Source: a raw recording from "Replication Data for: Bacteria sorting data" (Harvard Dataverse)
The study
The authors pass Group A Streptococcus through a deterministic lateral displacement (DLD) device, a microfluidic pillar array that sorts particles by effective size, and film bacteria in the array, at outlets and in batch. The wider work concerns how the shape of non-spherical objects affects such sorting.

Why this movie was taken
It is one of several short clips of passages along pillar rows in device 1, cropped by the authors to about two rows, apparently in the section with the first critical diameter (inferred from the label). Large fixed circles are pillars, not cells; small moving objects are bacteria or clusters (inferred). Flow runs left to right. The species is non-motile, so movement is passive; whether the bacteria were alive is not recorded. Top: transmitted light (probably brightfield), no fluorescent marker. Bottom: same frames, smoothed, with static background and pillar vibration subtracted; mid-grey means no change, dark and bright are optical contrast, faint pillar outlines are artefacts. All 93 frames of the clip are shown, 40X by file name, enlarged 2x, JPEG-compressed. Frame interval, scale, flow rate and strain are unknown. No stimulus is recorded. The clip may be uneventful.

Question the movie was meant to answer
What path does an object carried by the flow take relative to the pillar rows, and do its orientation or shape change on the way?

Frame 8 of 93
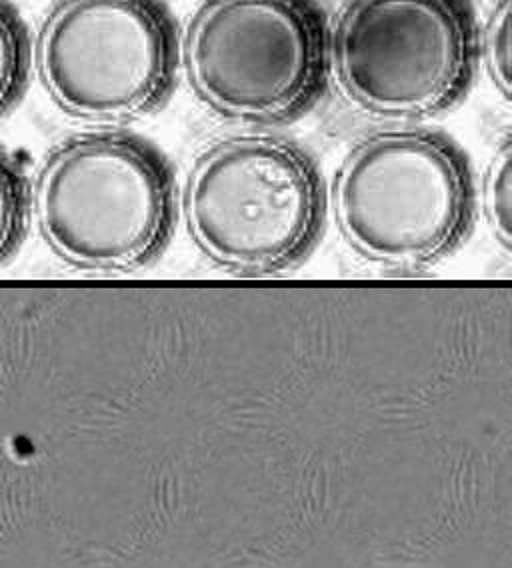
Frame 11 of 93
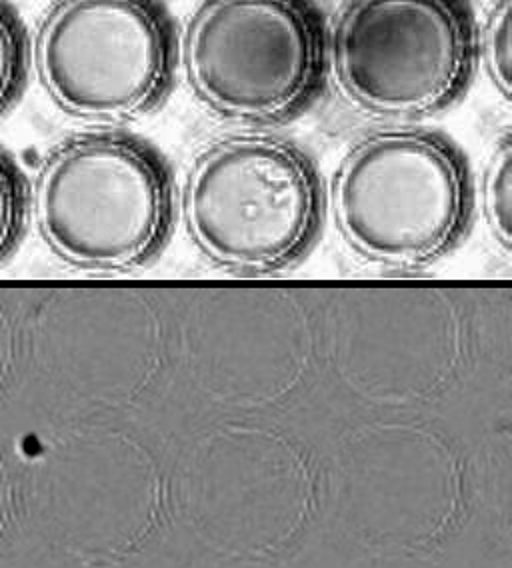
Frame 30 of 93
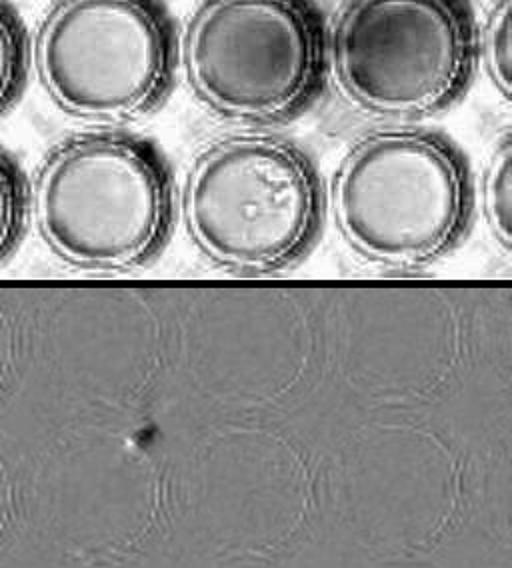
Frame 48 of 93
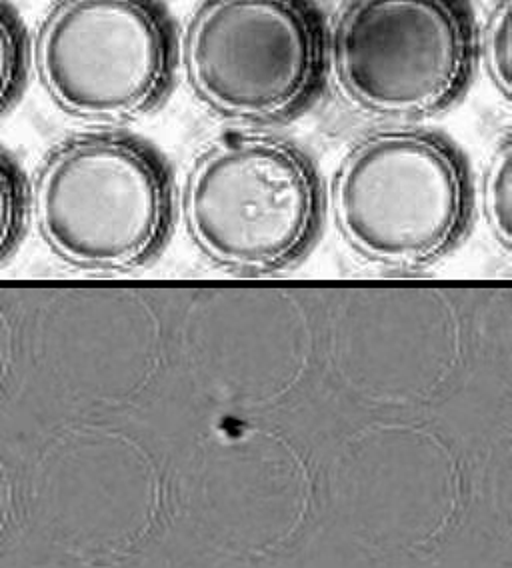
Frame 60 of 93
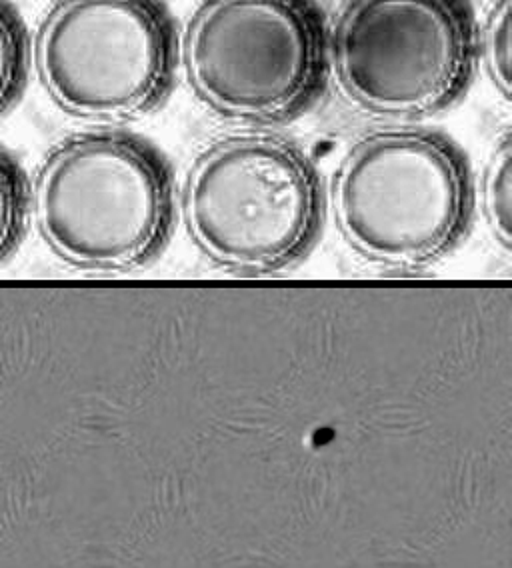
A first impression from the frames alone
Later dips are shallower and less slow: the object seems to move away from the pillar row. Seen: the dips near frames 11 and 37 reach the same level, but those near 61 and 83 are clearly shallower. By eye, the dip-to-crown swing falls by about a quarter after the middle pillar. Advance per frame in the recess rises by roughly half or more from the second recess (frames 35-40) to the third and fourth (58-64, 79-85), while crown speed rises only slightly, so the notes' single repeating cycle hides a trend. Established: a zigzagging particle should come closer to the row from pillar to pillar before it switches, while a bumped one should settle into a repeating offset. Inference: moving outward argues against an imminent switch. The object may still be settling after an earlier encounter, or an upright posture at a crown may have pushed it to a streamline farther out. This bears directly on displaced versus zigzag, which four unswitched gaps alone cannot decide.

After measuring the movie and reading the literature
One pillar pushes a drifting bacterial cluster outward
In one clip a small bacterial object passed the first of three pillars almost unmoved, was pushed outward by about a third of its width at the second, and left the third on the same line, which looks like ordinary bumping rather than a steady retreat from the row.

Tests missing or against come first. No zigzag clip, z information or contact measurement was available; whether in-plane angle predicts a push was tested and it did not; and the closest pass of all gave no push.

In a DLD sorter an object either follows the fluid between pillars or is bumped along a tilted row. The first reader saw one bacterial object dip less deeply, and move faster, in later recesses and read this as moving away from the row.

The change is real. Dips lie at y = 157.2, 156.4, 147.9 and 143.2, stable within 0.3 px across five trackers, with vibration of 0.10 px. The background-subtracted panel did not create it: two trackers used the raw panel. After removing the row's climb of about 2.9 px per pillar, mean swing still falls from 21.3 to 16.3 px. Recess speed rises 51-62% in the reader's windows but 24-35% when matched for position.

The form is not a gradual trend. Height 72 px before and after each pillar centre is 45.0/46.3, 46.5/54.6 and 49.2/54.6. The object passed pillar 1 almost symmetrically, was pushed outward by about a third of its diameter at pillar 2, and left pillar 3 on the same line. That is settling at a bump offset.

Another object on the very same pillars was pushed at pillar 1 and passed pillars 2 and 3 symmetrically, so the step is not fixed by the pillars. Across the three row-hugging objects, close entries were pushed in 4 of 5 passes and wider ones in 0 of 4, one incomplete; the cut was chosen after seeing the data. A fourth object, mid-gap, was pushed 8 px against this rule. All three comparison objects were pushed only at the leftmost pillar, so an edge or selection effect is possible. If mean flow ran along the row rather than horizontally, each push shrinks by 2.8 px but those at pillars 2 and 3 remain.

The nearest known result is the irreversible-collision model of PMC4985627: one exit offset after close collisions, symmetric passes otherwise. Contact is inferred, not seen. Left unexplained is pillar 1, entered nearly as pillar 2 was, without a push. Rotation changing effective size is known for red cells (PMC5052630), but here angle does not sort pushes across objects; height, diffusion or a local surface defect remain.

That outward motion argues against an imminent switch is undemonstrated: no object switched. The source paper could not be found, so it may already plot such paths. I judge this a modest, mostly expected case of DLD bumping.

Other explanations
1. Row tilt or unequal pillar positions alone: rejected as whole cause (5%). Clearance to fitted pillars still steps by 8 px with 1 px fit uncertainty. Tilt does explain most of the raw fall from dip 3 to dip 4.
2. Rising flow: unlikely (5%). Main crown speed rises only 8%, and low-Reynolds paths do not depend on flow rate (established). The faint follower is too dim for a strict control.
3. Orientation-dependent push: possible, but the available test does not support it (0.2). For the main object, upstream axis 121 degrees at pillar 1 (no push), 40 and 33 at pillars 2 and 3 (pushes). But other4 at 27 degrees is not pushed and at 59 is; the second object of other2 at 89 is. Angles alone do not sort pushes.
4. Height change in the channel, or diffusion: not excluded (15%). Recess contrast rises about 12%; crown speed relative to other4 is 0.71, 0.65, 1.05, though mostly because other4 slows. No z data.
5. Pillar-1 rim: the dark rim may bias frames 26-32, but the recess reading at frame 37 is the same with five trackers. A local surface irregularity is not excluded (10%); other4 was pushed at that pillar.
6. Left-edge optical or selection effect on the comparison objects: not excluded; it weakens the repeats but not the main step, which lies mid-image.
7. Continuing outward migration (the reader's trend): not supported; exits from pillars 2 and 3 agree within 1 px.

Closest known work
Nearest: PMC4985627 (Du and Drazer 2016; opened, passages read). Hard-core model: collisions at or below a critical incoming offset are irreversible and leave at that offset; wider ones are fore-aft symmetric. Same: equal exits at pillars 2 and 3, symmetric wide passes. Different: millimetre spheres driven by gravity. Left as new: only a bacterial example, and one close pass without a push.
PMC5052630 (Henry et al. 2016; opened, passages read): red cells in DLD, effective radius changing with tumbling, irregular lane-swap period. Different: deformable cells and lane swaps; here no swap is seen.
PMC13118485 (2026; opened, passages read): routing probabilities for microsphere clusters, N=60 DLD; cites 'Size-based sorting of dynamic bacterial clusters' (Akbari 2026, not opened) with dispersion near the critical diameter. Different: outlet statistics, no pillar-by-pillar path in the passages read.

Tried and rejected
Raw dip heights without tilt correction exaggerate the trend. The template fit for the cut-off left pillar was implausible (correlation 0.68) and unused. Crown orientations rejected because rim fringes corrupt the outline. In-plane angle as predictor of pushes failed across objects. The faint follower (about +3 and +1 to +5 px at two pillars, hand-joined points) is too dim to score. other3 tracks break up. The first pillar-template script failed and was rewritten.

